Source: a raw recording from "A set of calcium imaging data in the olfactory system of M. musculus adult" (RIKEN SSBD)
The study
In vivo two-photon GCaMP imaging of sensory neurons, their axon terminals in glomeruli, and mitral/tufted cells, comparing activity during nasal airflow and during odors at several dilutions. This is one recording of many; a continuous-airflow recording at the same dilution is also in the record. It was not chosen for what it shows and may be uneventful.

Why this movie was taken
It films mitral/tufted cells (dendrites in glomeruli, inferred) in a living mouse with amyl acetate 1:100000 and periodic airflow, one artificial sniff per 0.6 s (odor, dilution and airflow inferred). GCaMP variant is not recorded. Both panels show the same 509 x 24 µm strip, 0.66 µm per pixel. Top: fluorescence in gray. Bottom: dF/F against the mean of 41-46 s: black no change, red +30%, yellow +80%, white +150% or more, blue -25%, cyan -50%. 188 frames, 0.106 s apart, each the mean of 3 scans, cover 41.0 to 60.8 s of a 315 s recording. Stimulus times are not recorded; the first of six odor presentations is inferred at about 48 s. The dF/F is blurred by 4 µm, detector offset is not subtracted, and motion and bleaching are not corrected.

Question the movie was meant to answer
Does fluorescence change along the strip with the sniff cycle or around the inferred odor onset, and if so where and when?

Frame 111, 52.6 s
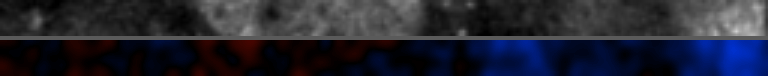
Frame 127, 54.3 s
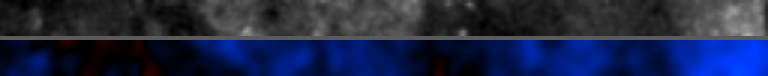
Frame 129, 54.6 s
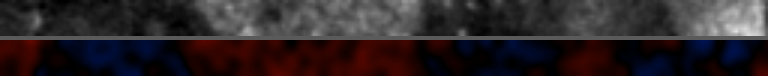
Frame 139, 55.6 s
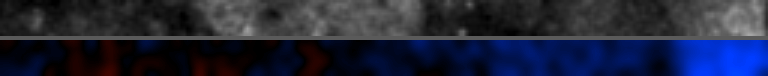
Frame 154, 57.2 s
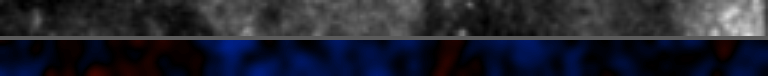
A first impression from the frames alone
A weaker odor responder loses its airflow rhythm peaks for about 10 s, while the stronger responder recovers at once. Frames: the unit rises to +45-50% at about 49.2 s and about +22% at 49.8 s. From about 50.7 s its sniff peaks fall from about +7% to about -2 to -6%, and they only return to near its mean later. At 51.7, 52.2 and 52.9 s it is low while tissue on both the patch side and the end side is raised. The broad patch responded more than twice as strongly, yet its sniff peaks are back to 4-7% within about a second. So the after-effect does not scale with calcium response size. Inference: lasting inhibition specific to this glomerulus, presynaptic suppression of its receptor axons, or receptor neurons whose odor adaptation also removes their airflow response. If airflow and odor act through the same transduction cascade, adaptation could reduce both. At 52.9-53.4 s the dip spreads into the dim gap beside the patch, so a local focus change remains possible.

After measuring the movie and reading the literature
One odor-activated patch stays quiet after the odor
After one brief faint odor, one of three odor-activated patches in a mouse's olfactory bulb responded only about half as strongly to each puff of air and had only partly recovered ten seconds later.

First, what could not be tested: this is one unit of three odor-excited regions, after one odor event. The later five presentations, sensory terminals and a focus marker are not available, and the only other movie (continuous airflow) shows no clear repeat.

Within that limit the drop is plain. The unit, about 45 µm wide and probably one glomerulus, responds to the dilute odor on two successive sniffs and then stays depressed. Its airflow rhythm falls to 0.44 of its former size, then 0.64, 0.71 and 0.68 in successive 2.4 s windows, and its mean is 17-25% low on the offset-clipped gray panel, about four times less on the color panel. All 8 sniffs in the first five seconds lie below the weakest of 12 pre-odor sniffs; later 5 of 8 still do in amplitude and 8 of 8 in mean. The first reader's peaks are reproduced, but the rhythm is weakened, not lost, and has not recovered by 60.8 s.

The effect is local. None of 63 other bin-windows falls by over 15% in mean. The broad patch, which responds more than twice as strongly, dips to 0.79 of its rhythm for about two seconds and then keeps 0.91-0.97, with no mean fall. So depression does not simply follow response size, although that rests on one comparator: the left unit is spared too but responds only half as strongly. The dim gap beside the patch also loses some rhythm (0.66).

Artefact is unlikely. Depressed and odor-excited footprints coincide (r=-0.91, both 45 µm), the post-odor image is a scaled copy of the earlier one, and shifts stay below 0.4 enlarged pixels. Every-third-frame subsets give the same result, so averaging and sampling did not produce it. The excerpt hides whether it recurs. A focus change or chance state change remains possible.

The cause is untested. The unit's odor response already halves between the two sniffs, which suits adapting input; lasting inhibition would look the same. The nearest opened paper links mitral/tufted suppression to reduced glutamate drive (PMC8059884), and odor adaptation of glomeruli is known (PMC4585128; PMC8474650). What is left as new is a brief odor reducing one unit's later response to plain air. Under continuous airflow the unit's dip is small and partly shared by unresponsive tissue. The likely source paper (Iwata et al. 2017, inferred) could not be read and may show this trial.

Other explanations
1) Local focus or motion change (about 0.07). For: no motion correction, no red marker, the adjacent gap loses rhythm, and a small shift of up to about 0.35 enlarged px (~0.2 µm) appears after odor in the same windows. Against: footprint equals odor footprint (r -0.91), all halves of the unit fall together, structure preserved (post image a scaled copy, slope 0.81, r 0.98).

2) Spontaneous state change that happened to coincide (about 0.08). For: one event, only 7 s of pre-odor record, one pre-odor sniff at +57%, and visible fluctuation under continuous airflow. Against: stable pre-odor windows; 0 of 63 other bin-windows and 0 of 70 in the other movie fall over 15%.

3) Bleaching or global airflow decline. Against: other rhythmic bins keep at least 0.78 of their rhythm, with partial recovery in the unit. Excluded as the main cause.

4) Display, baseline, averaging or excerpting. Sizes in percent depend on panel offset; ratios do not. Using every third frame gives amplitude ratios 0.57, 0.51, 0.54 and means 0.76-0.78, so sampling phase does not make it. Averaging 3 scans is constant through the movie. The 41-46 s baseline is representative of 46-48.6 s (ratio 1.00). Excerpting cannot create the step but hides whether the earlier 41 s or the later presentations look alike.

5) Lateral inhibition from the patch: not excluded. It would have to outlast patch excitation, which is near baseline by about 51 s.

6) Calcium-size-dependent buffering or undershoot: spoken against by one comparator (the patch), since the left unit's response is smaller.

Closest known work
Nearest opened: PMC8059884: glomerular glutamate and calcium show adapting and suppressive responses, and M/T suppression below baseline usually accompanies reduced glutamate, ascribed to OSN adaptation, receptor-level inhibition or loss of ET drive. Same: glomerular suppression below baseline. Left as new: suppression that follows excitation in the same unit and reduces the response to odor-free air for about 10 s or more.

PMC4585128 (opened): 30 s odor reduces later odor responses to 70% at 1 min, recovery by 6 min, ascribed to the periphery. Differs: long odor, odor test.

PMC8474650 (opened): M/T adaptation to repeated odor at 6 s intervals arising partly in the bulb; says recovery time remains to be determined. Differs: odor test.

PMC6597857 (opened): excitation and suppression by clean-air inhalation. Differs: no odor after-effect on it in the passages read.

PMC13116878 (opened): airflow-driven basal glomerular activity.

PMC3578271 (opened): OFF and inhibited juxtaglomerular cells.

PMC3610170, PMC4672005, PMC5719977, PMC5890244 (opened): habituation, history dependence or sister-cell diversity; no direct match in the passages read.

Patterson et al. 2013 PNAS odor afterimage: seen only in a reference list, not opened; a likely precedent for post-odor effects.

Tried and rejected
Rejected as main cause: bleaching, global airflow decline, display scaling, duplicate frames, saturation, sampling phase. Focus change judged unlikely, not excluded. Rejected as a repeat: continuous-airflow dip (block test p=0.04; 0 of 70 bin-windows over 15%). Rejected wording: 'loses its rhythm' (about halved), 'about 10 s' (not recovered by the end), and my own earlier claim that the left unit responds comparably (it is about half as strong in the lower panel). Recovery fit unusable. Ten literature searches gave no report of the same effect.

